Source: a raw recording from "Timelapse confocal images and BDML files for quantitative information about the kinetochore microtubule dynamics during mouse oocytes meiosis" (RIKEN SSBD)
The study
The authors film live mouse oocytes in meiosis I to examine how Aurora B/C kinase and PP2A-B56 phosphatase regulate kinetochore-microtubule attachment.

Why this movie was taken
It is one of a series from an experiment with the Aurora B/C inhibitor AZD1152, made to follow kinetochores and chromosomes over time. The archive labels every oocyte as treated, but controls may be included, so this oocyte's treatment is unconfirmed; dose and time of addition are unknown. Green: mEGFP-CENP-C (kinetochores). Red: H2B-mCherry (chromosomes). Microtubules are not labelled. Single panel: maximum projection of 17 confocal planes 1 µm apart, so depth is lost; 30 µm field around the chromosomes, not the whole oocyte; 0.059 µm per pixel (enlarged 2x). 151 time points from five joined segments; interval and real times unknown. File order was reversed so that the movie plays forwards (inferred). The field seems to be re-centred during imaging: sudden whole-field shifts are probably not chromosome movement, and chromosomes can leave the imaged volume. Planes were smoothed; contrast is fixed; there is no registration or bleaching correction. Faint speckle is noise.

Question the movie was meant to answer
How do the positions and arrangement of kinetochores and chromosomes change over time in this oocyte?

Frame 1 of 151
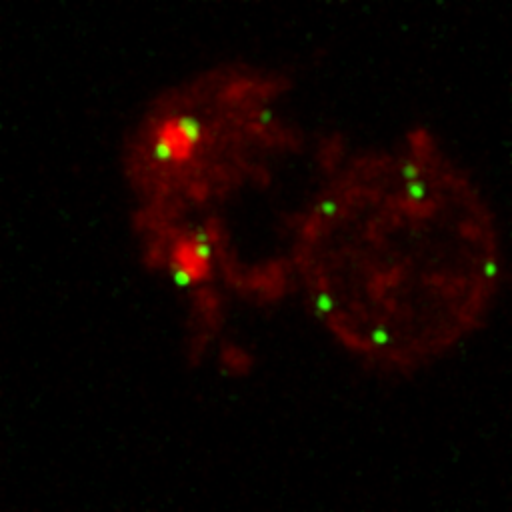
This mouse oocyte still appears to be in late prophase I, at the germinal vesicle stage, before its chromosomes have condensed and met a spindle. H2B-mCherry shows mostly diffuse chromatin, part of it wrapped around a sphere about 11 µm wide, probably the nucleolus. Two compact, H2B-rich masses carry CENP-C spots at their edges; these are probably chromocentres, where the pericentromeric heterochromatin of several chromosomes clusters. Other CENP-C spots lie on the nucleolar rim. Only about a dozen are visible, far fewer than the 40 kinetochore units (sister pairs) of 20 bivalents, so many centromeres are probably clustered, overlapping in projection or outside the imaged volume.

Normally, nuclear envelope breakdown releases condensing bivalents, homologous pairs held together by crossovers and cohesion. Microtubules then assemble a spindle without centrioles, and kinetochores make and correct attachments until homologues face opposite poles and can separate at anaphase I. CENP-C links centromeric chromatin to the outer kinetochore that binds microtubules. Aurora B/C phosphorylates that interface, loosening attachments so that errors can be corrected, while PP2A-B56 opposes it and stabilises them. AZD1152 tests this balance, but whether this oocyte received it is unconfirmed. With microtubules unlabelled, attachment will have to be inferred from kinetochore position and stretch.

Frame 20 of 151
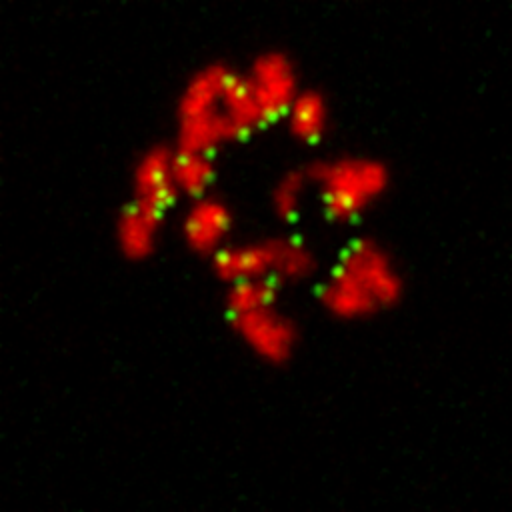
The oocyte has resumed meiosis and entered prometaphase I. The chromatin shell around the sphere shrank inward, from about 11 µm to about 8 µm at frame 8, and by frame 9 had collapsed into an irregular mass, drawing its CENP-C spots together. All the chromatin then gathered into a brighter, denser mass about 14 µm across by frame 11. This suggests that the nucleolus dispersed and the nuclear envelope broke down, although neither is labelled. H2B became over half again as bright within the chromatin while its total rose only slightly, so compaction, probably driven by condensin, explains most of the brightening. The two chromocentres then lost their identity as their chromosomes condensed and moved apart, and by frames 17–20 separate chromosome bodies had resolved.

Centromeres separated too: about 35 CENP-C spots are now distinguishable, close to the expected 40, supporting the idea that many had been clustered or outside the volume.

The chromosomes now form a loose ring about 17 µm wide, with many kinetochores on the inner edge, facing a chromatin-free centre. In other mouse oocytes, chromosomes gather around the young microtubule mass in a similar prometaphase belt, so a spindle is probably assembling there. Kinetochores show no clear two-sided alignment, so stable biorientation is unlikely yet.

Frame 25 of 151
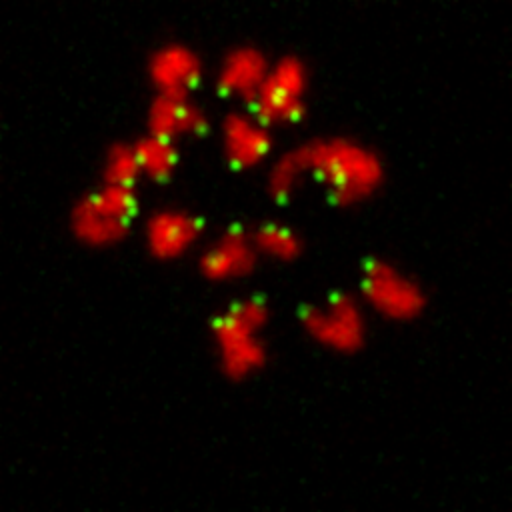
The oocyte remains in prometaphase I, and its bivalents are moving apart as individual units. The ring has widened from about 17–18 to 20 µm. On its lower side one chromatin mass gradually opened into two bodies, each with a pair of CENP-C spots on its inward end. The large upper cluster also broke up, and one body within it moved toward the centre over frames 22–24. Around 38–40 kinetochores can now be counted, so nearly the whole set of 40 is resolved.

Mouse centromeres lie near chromosome ends, so two spots at the tips of a V-shaped body are probably the paired homologues of one bivalent. Several such pairs still face the same way, which argues against widespread biorientation.

Inward kinetochores with arms outside fit lateral contact with a growing central microtubule mass, with arms probably pushed outward by chromokinesins. Further condensation, or a tilting belt seen in projection, could contribute to the spread.

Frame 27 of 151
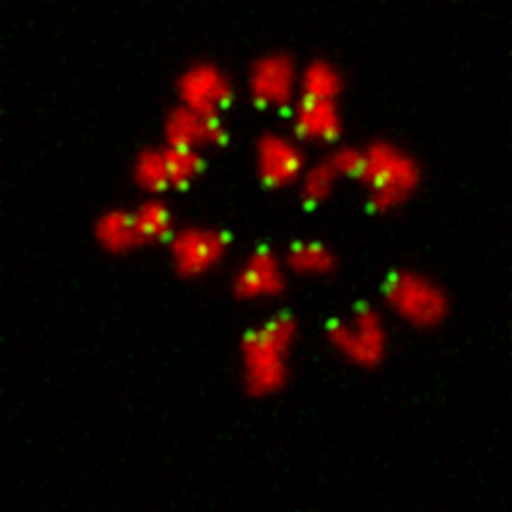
The bivalents remain in an open prometaphase belt and are separating within it, rather than lining up on a plate. After discounting a shared shift of about 2 µm, probably re-centring or whole-belt drift, the belt is still about 20 µm wide, so the earlier widening has paused. The rearrangement is local: on the left, one rounded chromatin mass carrying four CENP-C spots drew out into two lobes, probably two bivalents, and a gap opened between it and the bodies above.

In the long arc on the right, an inner kinetochore moved outward by almost 1 µm relative to its neighbours and the chromatin beside it narrowed, so this is probably two or more overlapping bivalents sliding or turning.

About 40 kinetochores remain resolvable. Most paired spots still face inward together, and none show a clear sustained stretch; the lower-right pair even drew closer, perhaps by tilting. Kinetochores are probably still in lateral or changeable contacts, but two frames cannot reveal whether Aurora B/C is inhibited.

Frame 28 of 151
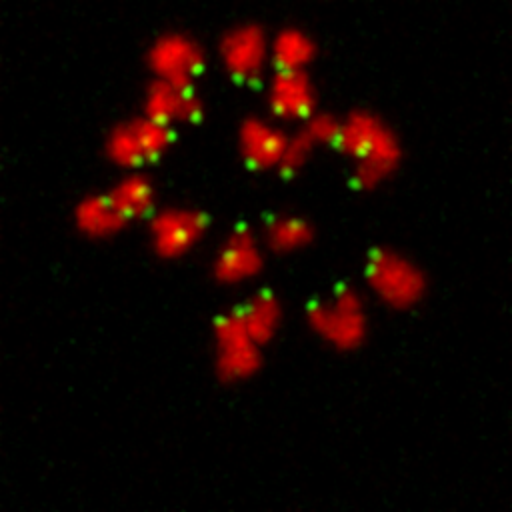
The oocyte remains in prometaphase I, with its bivalents still turning and separating individually inside the belt. Most of the roughly 2 µm displacement is shared by all kinetochores, so it is probably re-centring or whole-belt drift; the belt's long dimension gains only about 0.6 µm, too little to establish renewed spreading.

The clearest local change is in the lower cluster, where a notch opens between two chromatin lobes and the row of four CENP-C spots lengthens from about 2.3 to 3.1 µm, as expected if two overlapping bivalents are sliding apart. Near the centre, one bivalent and the slender chromatin beside it draw together, their nearest kinetochores closing from about 2.7 to 1.9 µm.

The small central bivalent's kinetochores separate from about 1.1 to 1.6 µm, but a pair at the top closes by a similar amount. Tilting or fluctuating microtubule forces fit this better than the onset of biorientation, since most pairs still face inward together.

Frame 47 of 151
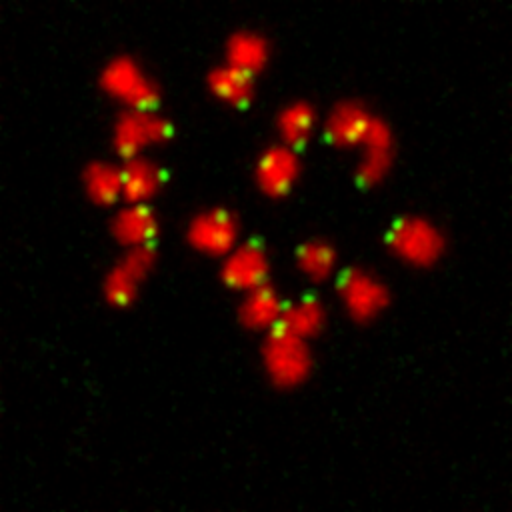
The oocyte remains in prometaphase I, but a minority of bivalents may now be moving from same-side kinetochore contacts toward opposing ones. On the left, one bivalent draws out into a slender bridge with CENP-C at each end; its kinetochores separate from about 1.5 µm at frame 37 to over 3 µm by frame 41 and stay apart. A neighbour's kinetochores part later, from about 1.4 to 2.7 µm. This persistence fits tension from opposing microtubules, although overlap or tilting could mimic it. Pairs at the right and bottom still face inward together, and no plate has formed.

One inner bivalent crosses about 7 µm of the open centre and joins the lower group, suggesting that microtubules or motors are carrying it. Mainly after frame 34, the belt also turns gradually by roughly 10–20°. Re-centring cannot cause this; probably the spindle or the oocyte rotates.

The belt stays about 21 µm wide with some 40 kinetochores, so rearrangement has replaced spreading. Aurora B/C activity cannot be inferred from this.

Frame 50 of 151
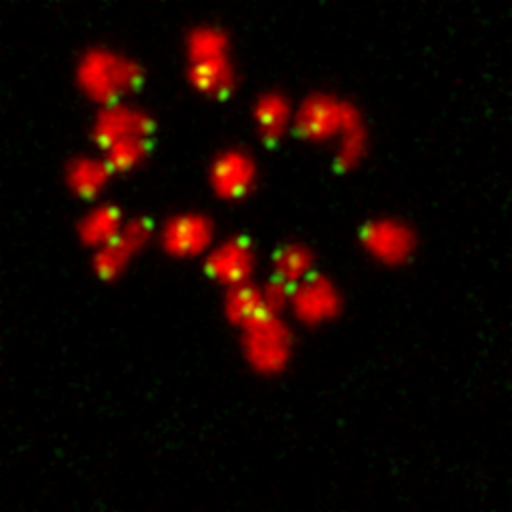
The oocyte remains in prometaphase I, and more bivalents are trying orientations other than both kinetochores facing inward. The upper-left bivalent's paired kinetochores part in steps, from about 0.7 µm to 0.8, 1.2 and then 1.8 µm, as one shifts toward the belt's interior. The lower-right pair opens from about 0.5 to 1.4 µm, mostly in the last frame, so that change needs confirmation. The slender left bivalent holds its kinetochores 3.6–3.9 µm apart and its stretched neighbour stays near 2.7 µm, which strengthens the case for sustained tension there, probably from opposing microtubules.

Transport continues without stretch: beyond the shared shift, one central bivalent moves about 1 µm toward the left group with its kinetochores still about 1.6 µm apart, consistent with lateral or unbalanced contacts. The far-right and bottom pairs remain together on their inward sides. Biorientation is therefore probably arising bivalent by bivalent, while the belt stays about 20–21 µm wide and no plate forms.

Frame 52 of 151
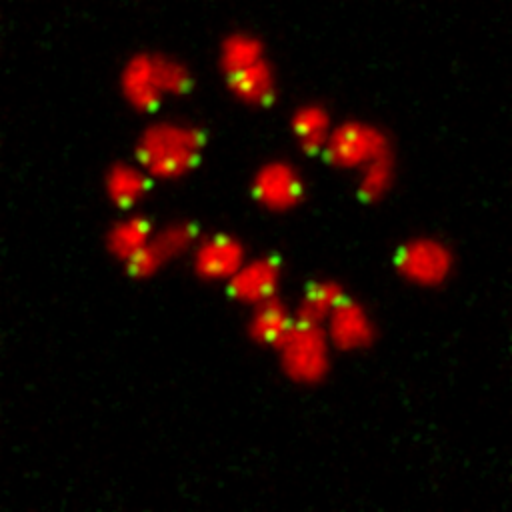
More bivalents are drawing their homologous kinetochores apart, so the oocyte appears to be advancing toward biorientation within an unaligned prometaphase belt. The central bivalent's CENP-C spots separate steadily from about 1.6 to 1.9 to 2.2 µm and now sit on opposite flanks of its chromatin. The bivalent between it and the left group follows, from about 1.0 to 1.6 µm, as its kinetochores approach opposite edges. Microtubules are probably beginning to pull each pair in opposing directions, though bivalents tilting into the image plane would look similar.

The upper-left pair continues from about 1.8 to 2.3 µm while the arms open into an arch, supporting a sustained change. The slender left bivalent remains extended, at about 4 µm. In contrast, the lower-right pair appears to close again, so its earlier opening was probably transient, although crowding makes pairing uncertain there.

The far-right pair still faces inward. After discounting a shared shift of roughly 2.4 µm, the belt remains about 20 µm wide.

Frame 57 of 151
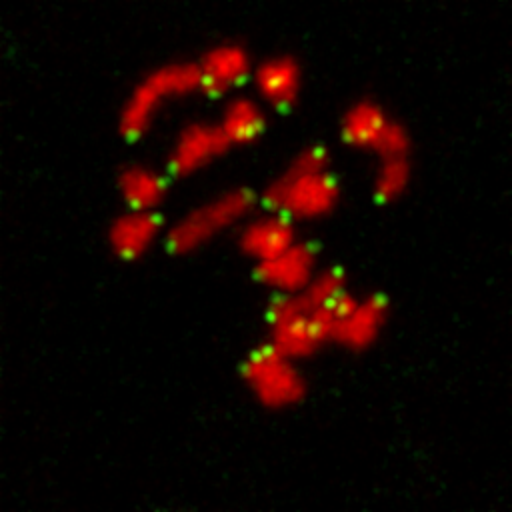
The oocyte's bivalents are coming under bipolar tension along a shared axis, so a bipolar spindle has probably formed, although microtubules are unlabelled and no plate exists yet. The upper-left bivalent draws out steadily, its kinetochores parting from about 2.2 to roughly 5.5 µm. The slender left bivalent lengthens from about 4.2 to 5.5 µm, and the mass above it resolves into a round body and a drawn-out bivalent roughly 4.8 µm long. These three now lie nearly parallel with CENP-C at their ends. Tilting alone would not explain such lengthening and thinning together, so opposing pulls are now more likely. Continuous chromatin shows that homologues remain linked; this is not anaphase.

The far-right bivalent's same-side pair opens from about 0.6 to 2.3 µm by frame 55 as it travels inward and joins the lower group, suggesting that reorientation accompanied transport. The bottom bivalent still appears to keep its kinetochores on one side. Strong stretch before alignment could reflect stable attachments, but does not reveal whether Aurora B/C is inhibited.

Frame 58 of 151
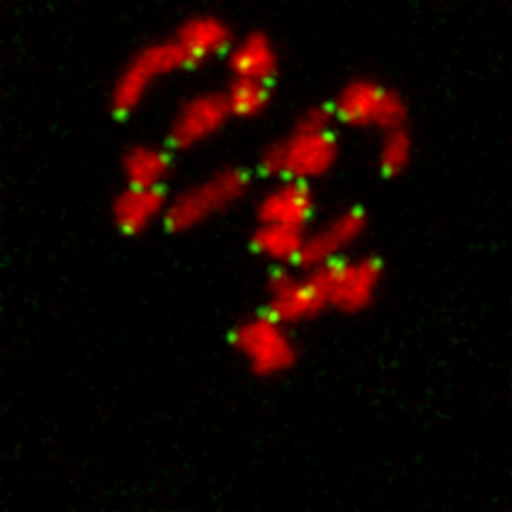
The oocyte's bivalents are continuing to come under bipolar tension, still one by one within an unaligned prometaphase arrangement. The slender bivalent beside the rounded central one stretches, its kinetochores parting from about 4.2 to 5.4 µm. In the lower group, another drawn-out bivalent separates from its neighbours and slides roughly 1.5–2 µm beyond the shared shift, with CENP-C at each end about 4.6 µm apart. Both lie along the same axis as the extended left bivalents, which hold near 5.5 µm, strengthening the case for one bipolar spindle axis.

The bottom bivalent's same-side pair appears to open by about 1 µm, possibly the start of its reorientation, though a neighbour's CENP-C spot makes pairing uncertain. One bivalent below the central pair shifts sideways by about 1 µm with its kinetochores still close together, so it is probably being carried by lateral or unbalanced contacts. Chromatin still joins the stretched homologues, so cohesion and crossovers are apparently resisting the pull.

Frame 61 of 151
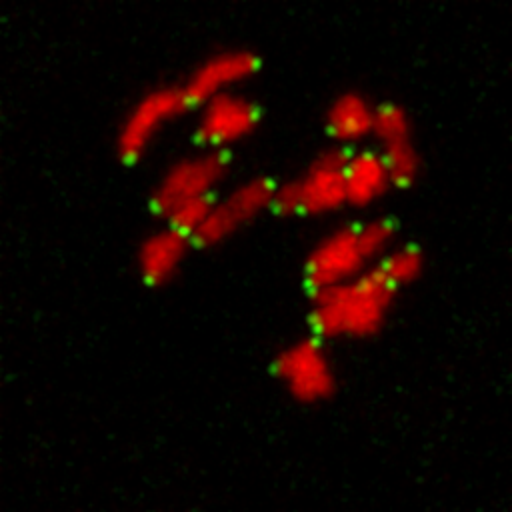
More bivalents are coming under bipolar tension and packing side by side, so the oocyte is moving toward congression while still in prometaphase I. The top bivalent stretches progressively, its kinetochores parting from about 1.5 to 4.4 µm as its rounded chromatin thins into a rod. The extended left bivalents hold near 5–5.5 µm, suggesting their attachments withstand sustained load. In the lower group, CENP-C spots sort toward opposite flanks of neighbouring, roughly parallel bivalents, the start of local alignment.

One compact bivalent instead appears to travel about 5 µm relative to the central rounded one, from below it to its far side. Its two kinetochores, about 1 µm apart, lead and its chromatin trails, so both are probably being pulled toward the same pole, by mono-oriented or lateral contacts.

The far-right arch resolves into a drawn-out bivalent and a round one whose kinetochores share a side. The bottom pair's spacing fluctuates, so its reorientation remains unconfirmed.

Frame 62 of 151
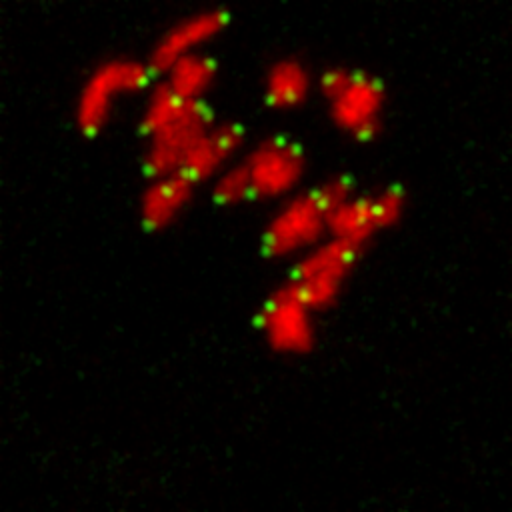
The oocyte's bivalents are packing side by side toward alignment, still in prometaphase I, while one unaligned bivalent is carried farther away. Beyond a shared shift of roughly 3 µm, probably re-centring or whole-group drift, the compact bivalent beside the central pair seems to travel another 4 µm to the far-right bivalent. Its kinetochores stay about 1.2 µm apart and lead, its chromatin trailing, so both are probably still pulled toward one pole. The central pair stays drawn out with CENP-C on opposite flanks.

The top bivalent stretches from about 4.4 to 5.3 µm, but the slender one nearest the center closes against the left group and appears to shorten from 5.5 to about 3.7 µm. Tension probably fluctuates as these bivalents align, though tilting or mistaken pairing in the crowd could contribute.

The bottom bivalent's orientation stays uncertain. Its two nearest CENP-C spots lie about 1 µm apart on one side, but a third spot lies about 3 µm from the outer one along the spindle axis, the same separation as in the previous frame. One of the close spots may therefore belong to a bivalent overlapping it, and the bottom one may already be bioriented with its chromatin bulging sideways.

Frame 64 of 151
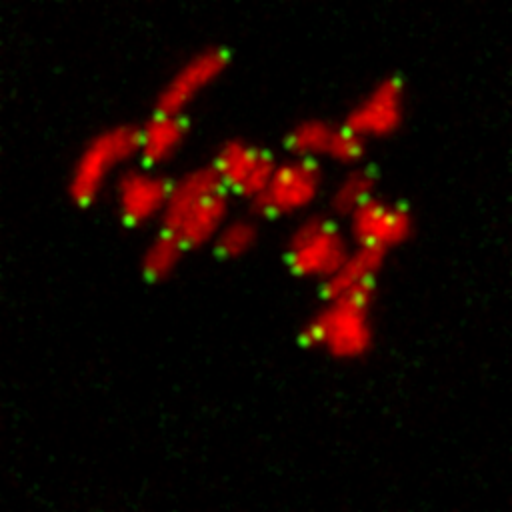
The oocyte is still in prometaphase I, but two bivalents at the far right are now joining the common spindle axis. The compact bivalent just carried there, whose likely kinetochore pair lay about 1.2 µm apart on one side, becomes wedge-shaped with CENP-C at both ends, 3.9 then 4.2 µm apart and roughly parallel to the stretched left bivalents. Its neighbour stays near 4 µm long but swings about 40° beyond the group's turn, suggesting that unequal pulls are reorienting it.

A different bivalent, the round, isolated one, travels about 3–4 µm toward the left group, mostly in the first step. Its kinetochores share the leading side, so it is probably carried by unbalanced or lateral contacts.

The whole array turns by roughly 8–10°, probably spindle or oocyte rotation. The top bivalent holds near 5.3 µm. At the bottom, a dim tongue of chromatin now runs to the outer of the two CENP-C spots, so these two spots probably cap two overlapping bivalents rather than one one-sided pair. On that reading, one is drawn out over about 5 µm and the other keeps its kinetochores about 3 µm apart. A faint central body shows only one clear CENP-C spot; its partner is probably hidden or out of the volume, so this does not show homologue separation.

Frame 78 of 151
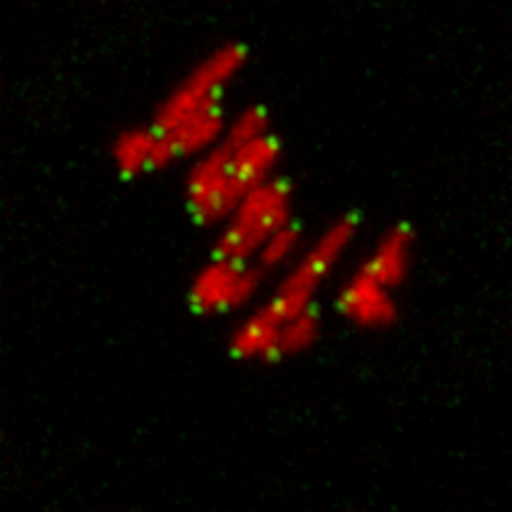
The oocyte's bivalents have congressed into a loose, staggered plate, so it is now in late prometaphase, close to metaphase I. Nearly all bivalents lie parallel, with CENP-C toward opposite flanks, and their spread along the inferred spindle axis has shrunk from about 18 to 13–14 µm. This fits balanced pulls from opposite poles, with chromokinesins and lateral sliding probably helping.

First, by frames 65–66, the lower cluster opens into a drawn-out bivalent over 5 µm long and a round one with kinetochores about 3 µm apart along the same axis. Most of the congression follows between frames 66 and 71. The top and left bivalents, first nearly end to end, slide until they lie side by side, and the far-right outliers join the band. Two bivalents left on the lower-left side rejoin by about frames 73–76.

The top bivalent now appears about 6.8 µm long. Near the right, a thin chromatin strand about 10 µm long carries several CENP-C spots, so it is probably two overlapping bivalents, not separating homologues. Beside it, a rounded bivalent seems to have two kinetochores on one side, but it overlaps a slender neighbour. If the two close spots belong one to each, the slender bivalent spans about 5.5 µm and the round one about 3.3 µm, both nearly constant over frames 73–78, so both may be bioriented. Congression alone cannot reveal Aurora B/C activity.

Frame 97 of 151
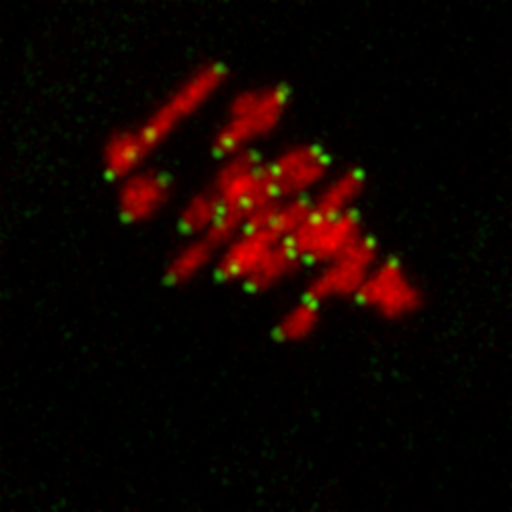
The oocyte approaches metaphase I, but its plate loosens before tightening again. Between frames 78 and 88, the array's length along the spindle axis grows from about 13–14 to 20 µm as a round bivalent near the top and a small one at the bottom stray toward opposite poles. Both keep CENP-C at opposite ends, roughly 4 and 3 µm apart, so they are probably bioriented but unequally pulled. By frames 91–94 the round one has closed back in and the small one has come nearer, though it stays just off the plate's edge. The array returns to 12–13 µm, now a straighter band perpendicular to the steady spindle axis.

The far-right round bivalent was probably bioriented throughout. Until frame 83 two CENP-C spots lie close together on its side, but it overlaps a slender neighbour; at frames 84–86 the two slide apart and the neighbour's dim chromatin can be followed to one of those spots. Assigning one spot to each keeps the round bivalent's kinetochores 3.0–3.8 µm apart and the neighbour's 5.2–5.7 µm apart before and after, with the round one's chromatin bulging sideways. A late reorientation is therefore not needed to explain these frames, and they do not show error correction or Aurora B/C activity.

The longest bivalent remains near 7 µm if the overlap with its neighbour is read correctly. Chromatin continuity gives no sign of anaphase.

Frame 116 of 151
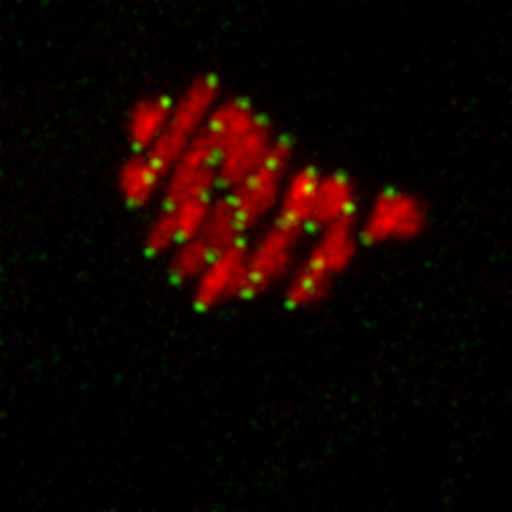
The oocyte stays near metaphase I, with homologues joined and under bipolar tension, but its plate loosens again and then tightens. The array's length along the spindle axis grows from about 12 to 17 µm by frames 110–113, as a slender bivalent strays toward the lower-left pole and others toward the opposite one. By frame 116 it is back near 12 µm. The strays keep CENP-C at both ends, so unequal or fluctuating pulls on bioriented bivalents explain this better than lost attachment.

The small bottom bivalent, outside the plate since before frame 97, appears to rejoin last, between frames 113 and 116. A round left-edge bivalent, its kinetochores about 3 µm apart, probably slides along the long strand then too, though crowding makes its identity uncertain. The far-right bivalent drifts sideways by frame 107 and partly returns, but its kinetochores stay about 3 µm apart, supporting lasting biorientation.

The spindle axis turns gradually by 10–15°. Many bivalents remain staggered, two deep, and no homologues separate.

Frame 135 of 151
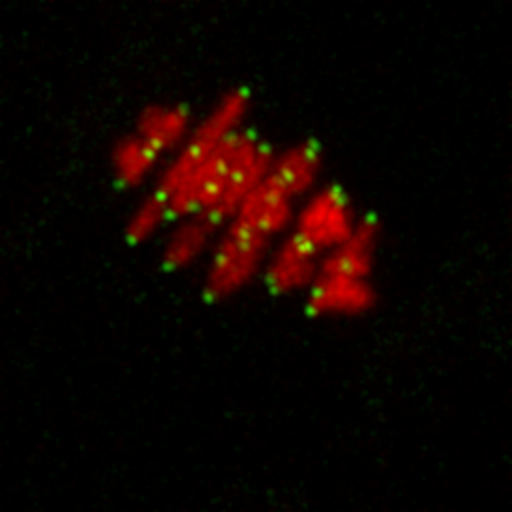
The oocyte stays near metaphase I, with bioriented bivalents still oscillating along the spindle axis as the plate loosens again and then packs more tightly. The array's length along that axis grows from about 12 to 16 µm by frame 121, recovers to 11–12 µm at frame 124, nears 15 µm again at frames 128–129, then falls to about 11 µm, about as narrow as any earlier measurement.

Single bivalents drive this. Two round left-edge bivalents make the largest excursion: their centres part from about 4 to 8 µm by frame 120, close to about 4 µm by 122–125, part again to nearly 6 µm at 129 and finish near 3 µm, each still holding CENP-C at both ends. A round one near the right strays the opposite way at frames 118–122 with its kinetochores about 3.4 µm apart, then returns by frame 125. The far-right bivalent joins the band's edge between frames 129 and 132.

Growing and shrinking kinetochore microtubules, with polar ejection on the arms, probably produce these excursions. Many bivalents remain staggered, about 38 kinetochores are distinguishable, and no homologues separate. The shared tightening does not establish readiness for anaphase or reveal Aurora B/C activity.

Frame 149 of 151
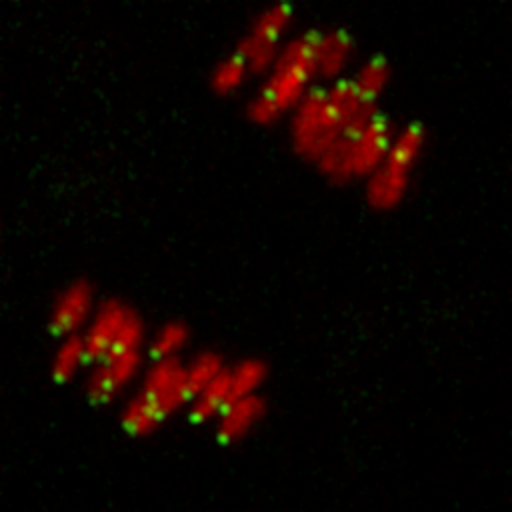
The oocyte has entered anaphase I: homologues have let go and moved toward opposite poles. Through frame 147 the bivalents stay joined, and the plate packs down to about 9–10.5 µm, the tightest so far, with CENP-C lined up more distinctly along its two poleward edges. At frame 148 the homologues have parted almost together: CENP-C falls into two sets averaging about 10 µm apart, up from roughly 6, while arms of the two sets still touch near one edge. By frame 149 two chromosome groups lie about 18 µm apart, centre to centre, along the former spindle axis. CENP-C leads and the arms trail toward a midzone free of visible chromatin bridges or laggards.

Known mechanism, unlabelled here: once the spindle checkpoint is satisfied, APC/C activates separase, which cleaves arm cohesin; shugoshin and PP2A-B56 protect pericentromeric cohesin, keeping sisters paired. Kinetochore microtubules and spindle elongation probably both drive the separation, but speed is unknown.

About 20 CENP-C spots are distinguishable in each group, as expected if all 20 bivalents divided evenly, although overlap makes this provisional. Apparently even segregation fits successful biorientation but does not settle Aurora B/C activity.

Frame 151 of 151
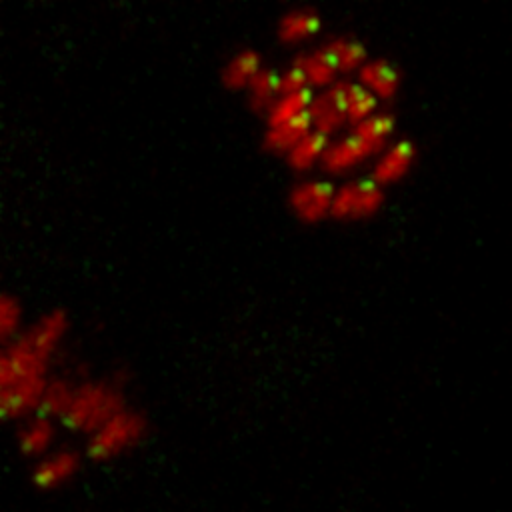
The oocyte is continuing anaphase I, and its homologue groups are still moving apart. Their centre-to-centre distance grows from about 18–19 µm to at least 23 µm, with each step smaller than the initial jump. Spindle elongation (anaphase B) probably contributes most now, but missing intervals and a lower group partly outside the field make that provisional.

CENP-C still leads at the poleward ends, some of it as close doublets on one chromosome body, as expected if sister kinetochores stay together. The upper group rounds from a slanted band into a cluster of about 17–18 distinguishable chromosomes, which look shorter. The lower group dims and blurs. A tilting spindle probably explains both, so the true separation may be larger.

No bridge or lagging chromosome is visible in the midzone, supporting even segregation. Chromatin remains condensed, as expected for oocytes entering meiosis II without interphase; polar-body extrusion is not shown. This outcome cannot settle whether Aurora B/C was inhibited.

